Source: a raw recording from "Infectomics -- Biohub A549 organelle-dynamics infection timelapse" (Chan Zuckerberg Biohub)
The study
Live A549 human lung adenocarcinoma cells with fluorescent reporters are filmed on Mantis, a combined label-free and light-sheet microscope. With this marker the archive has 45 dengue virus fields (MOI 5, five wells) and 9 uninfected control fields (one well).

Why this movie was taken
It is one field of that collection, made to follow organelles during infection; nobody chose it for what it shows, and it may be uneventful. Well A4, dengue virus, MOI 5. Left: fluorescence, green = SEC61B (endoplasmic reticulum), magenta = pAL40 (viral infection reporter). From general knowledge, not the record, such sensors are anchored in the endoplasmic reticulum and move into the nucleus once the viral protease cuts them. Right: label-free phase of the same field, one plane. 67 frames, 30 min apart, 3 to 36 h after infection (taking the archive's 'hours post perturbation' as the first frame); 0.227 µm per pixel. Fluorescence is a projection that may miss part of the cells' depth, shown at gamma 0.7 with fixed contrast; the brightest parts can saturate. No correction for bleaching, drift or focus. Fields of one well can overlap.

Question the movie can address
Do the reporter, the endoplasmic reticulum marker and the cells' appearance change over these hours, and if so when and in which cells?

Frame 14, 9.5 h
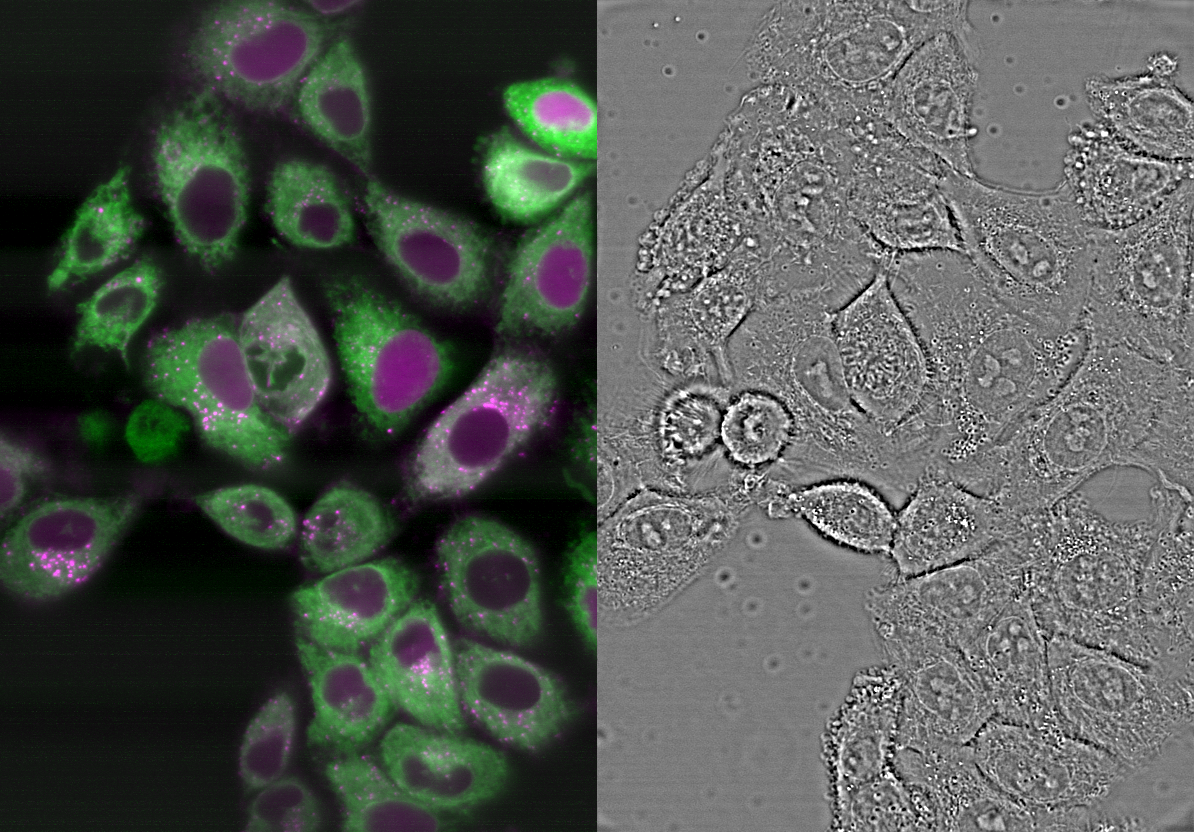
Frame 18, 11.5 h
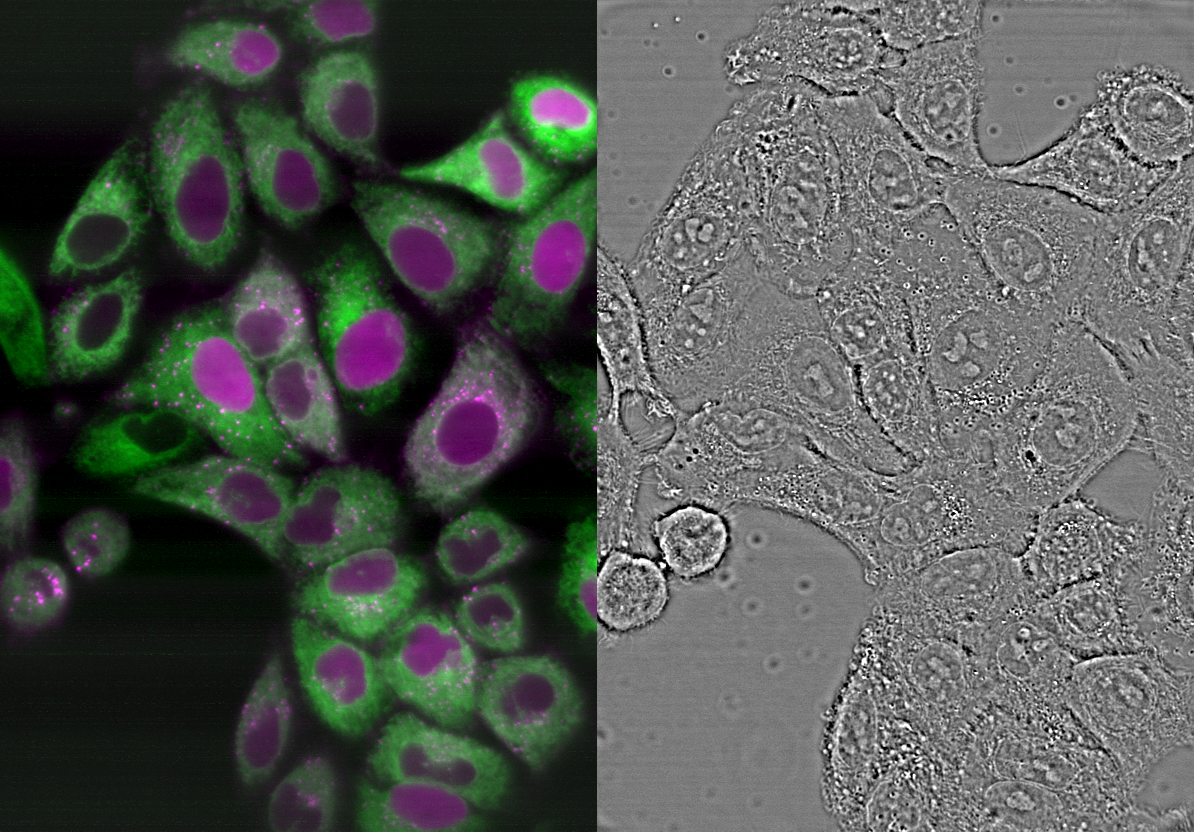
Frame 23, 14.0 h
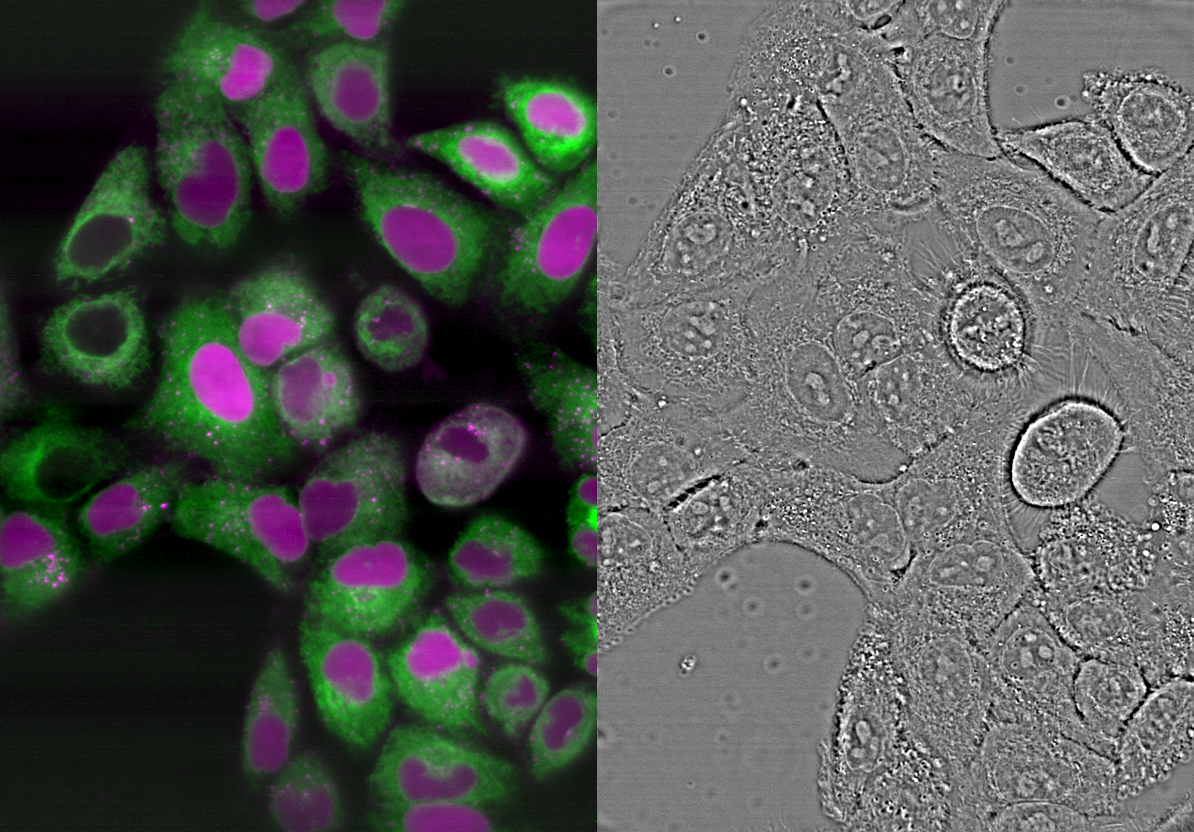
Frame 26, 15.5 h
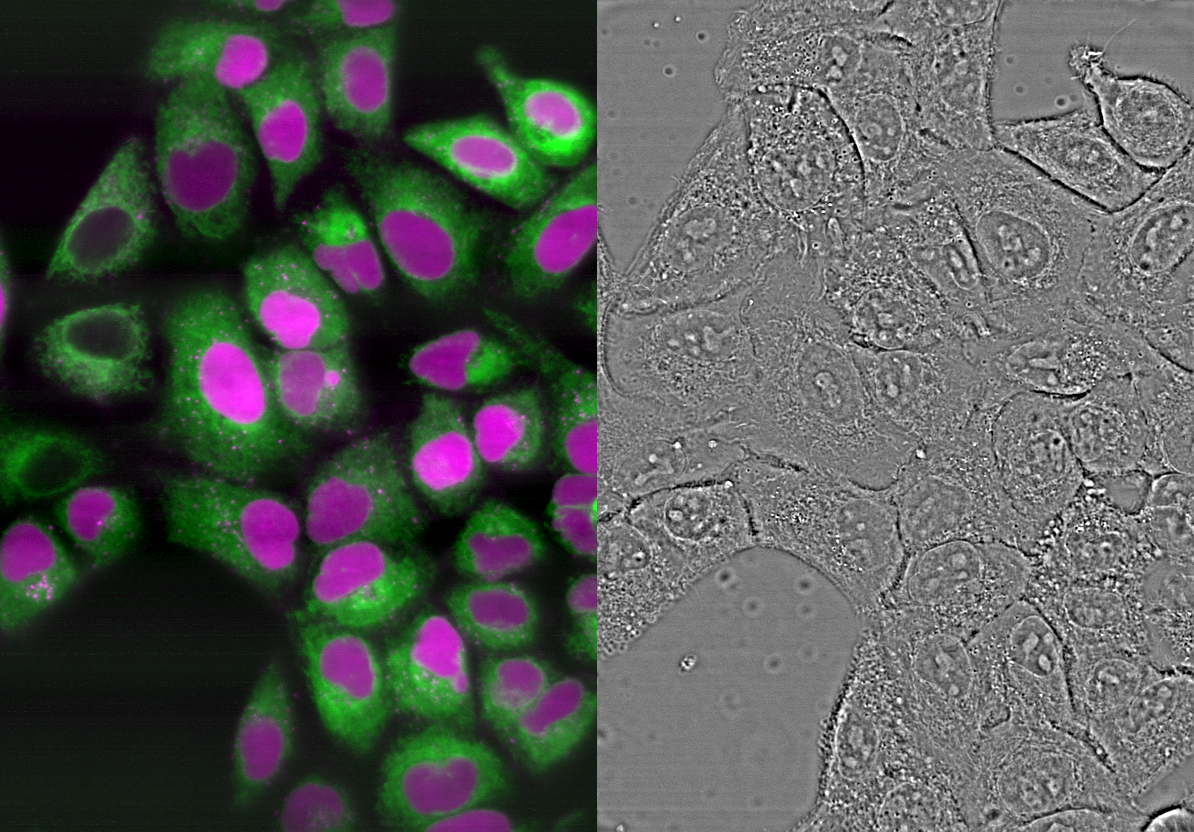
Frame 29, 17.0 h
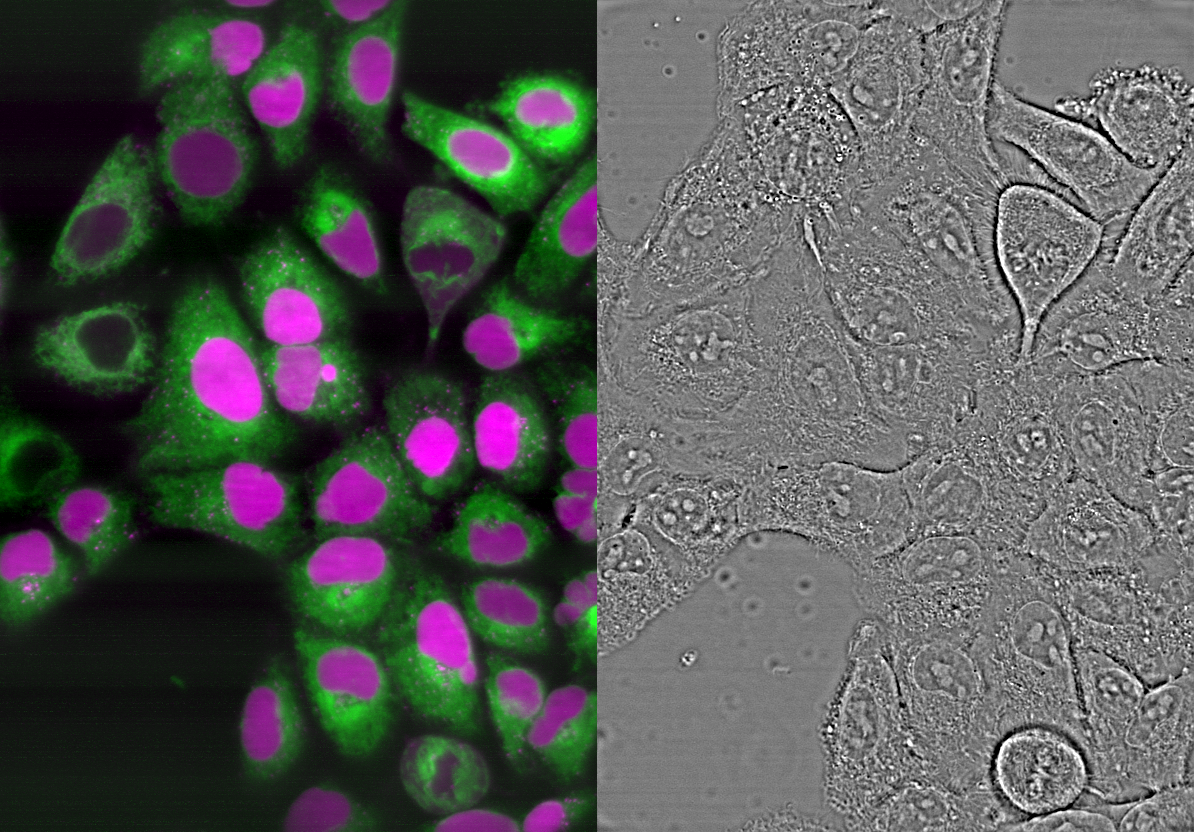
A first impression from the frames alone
A probable micronucleus stays import-competent for about 14 h, holds more reporter than its own nucleus, then vanishes in one step. Seen: a SEC61B-rimmed body appears after division, outshines the main nucleus in reporter from about 14 h, sits in the dense ER zone, and disappears between 28.5 and 29.0 h as the main nucleus brightens by about a quarter. Established: many micronuclei import poorly and rupture early. Inference: this one kept a sealed, importing envelope, and the cleaved fragment acts as a live integrity sensor. Its loss could be rupture, fusion with the nucleus, or movement over it. Rupture would expose DNA to cytosolic sensing in an infected cell. No DNA label proves that it is a micronucleus.

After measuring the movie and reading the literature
Tiny side nucleus hoards viral reporter, then empties
In one dengue-infected cell, a small membrane-rimmed body that appeared after a division, probably a micronucleus, held more of the infection reporter than the main nucleus for about 17 hours, then vanished within half an hour while the main nucleus brightened.

A chromosome left behind at division often gets its own small envelope, a micronucleus. Many import poorly and rupture. This movie appears to catch one that imports well and then fails. It has no DNA, lamin or cGAS label, no z-stack and 30 min frames, so identity and rupture are inferences.

A cell divides at 9.5-10 h. From 11 h its lower daughter carries a round body beside the nucleus, rimmed by ER marker and excluding it. As the viral protease frees the reporter, nucleus and body fill together. In linear intensity the body holds about 1.6-1.7 times the nuclear level from 11 to 16 h, so it leads from the start, not only from 14 h. After 16.5 h it saturates the display and only a lower bound remains, at least 1.8 times at 28.5 h. It lasts about 17 h.

Between 28.5 and 29.0 h it vanishes in both channels, and lumpy ER fills the hole. The nucleus rises 29% in mean with a 4% change in area; 29 objects have a median change of 2%. Relative to a neighbouring nucleus, its total was 0.74-0.79 for 13 frames, then 0.95. The gain (452 units) is near the body's minimum content (374), and no bright disc lies over the nucleus. Some measurements weaken this: the nucleus had dimmed over the three frames before, the relative gain faded within about 3 h, and the body was saturated. A match in amount is therefore approximate.

Projection matters. If the archive's projection is a maximum, summed pixels are not total content, and thickness differences could alter the body/nucleus ratio. It would not readily create a one-frame loss together with a nuclear gain and a change in ER. Rupture with re-import fits best; fusion is next, because body and nucleus touched just before.

Two lasting filled bodies were seen in 5 infected fields, scanned by eye on sampled frames. The second, in well B2, also followed a division, exceeded its nucleus for several hours, then matched it and survived to the end. Loss with nuclear gain is 1 of 2 bodies. The one opened control cannot test this, since its reporter stays uncleaved.

No paper accompanies the record. NLS proteins are standard gauges of micronuclear integrity (PMC8605325) and have been followed live (PMC10837050); the dengue reporter principle is published (PMC9640912). What remains is one clear example with over-concentration and a likely handover to the nucleus, in an infected cell but with no evidence that infection caused it.

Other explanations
1. Fusion with the nucleus, about 20%. For: contact at frames 50-52, contents roughly conserved, area +4%. Against: no neck or bulge at frame 53, lumpy ER at the old site. A3 buds do rejoin, with a visible neck.
2. Body moved over or under the nucleus or left the projected depth, about 5%. Against: a saturated 5 µm disc over the nucleus should show in a maximum or summed projection and does not; leaving the depth alone would not brighten the nucleus. The short-lived gain and unknown projection keep it open.
3. Not a micronucleus (aggregate, vacuole, taken-up fragment), about 10%. For: smooth and dark in phase; an apoptotic corpse lies over the cell from 22.5 h. Against: precedes the corpse by over 10 h, follows mitosis, has an ER rim.
4. Exposure, focus or bleaching step alone, about 3%. Against: median change 2% in 29 objects, and the neighbour-normalised step. It may contribute a few per cent.
5. High ratio from a poorly filling main nucleus or from projection depth, not a strong body. Open: this nucleus looks dimmer than its true sister.

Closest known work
Nearest: PMC10837050 (opened, passages read): live NLS-tagged mCitrine shows micronuclei as cytosolic foci after mitosis and follows their interphase fate with cGAS; after irradiation about 10% of micronucleus-positive cells showed the interphase cGAS event. Same: live NLS reporter in micronuclei. Differs: no virus; no over-concentration or transfer to the nucleus in the passages read. What is left as new: one body richer than its nucleus, and one loss coinciding with nuclear gain, in an infected cell.
PMC8605325 (opened, passages read): GFP-NLS is a standard integrity marker; almost all micronuclei were able to import.
PMC8080619 (review, opened, passages read): rupture frequent and irreversible; lagging chromosomes import poorly. This body imports better than that model predicts.
PMC9640912 (opened, passages read): dengue protease-released NLS reporter with ER marker, live; a find for 'micronucle' gave no passage about them.
Not opened, abstract only: PMC6465242 (envelope collapse in micronuclei), PMC5814256 (lagging chromatin fails to recruit pores), PMC6051344 (micronuclear chromatids in later divisions).

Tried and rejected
Overlay and global brightness as sole causes, disfavoured. Automatic detection of similar bodies failed twice: a shape filter found the known body in only 6 frames, a blob filter was swamped by nuclear corners; so the other fields were scanned by eye on 6 frames each, a minimum count. Tracking of the main body before frame 22 jumped to other spots, so early values use hand positions. B2 nuclear values before frame 31 appear to sample another nucleus and are not used. A3 candidate was a bud. My first version called the comparison nucleus a sister; it belongs to a neighbouring cell.

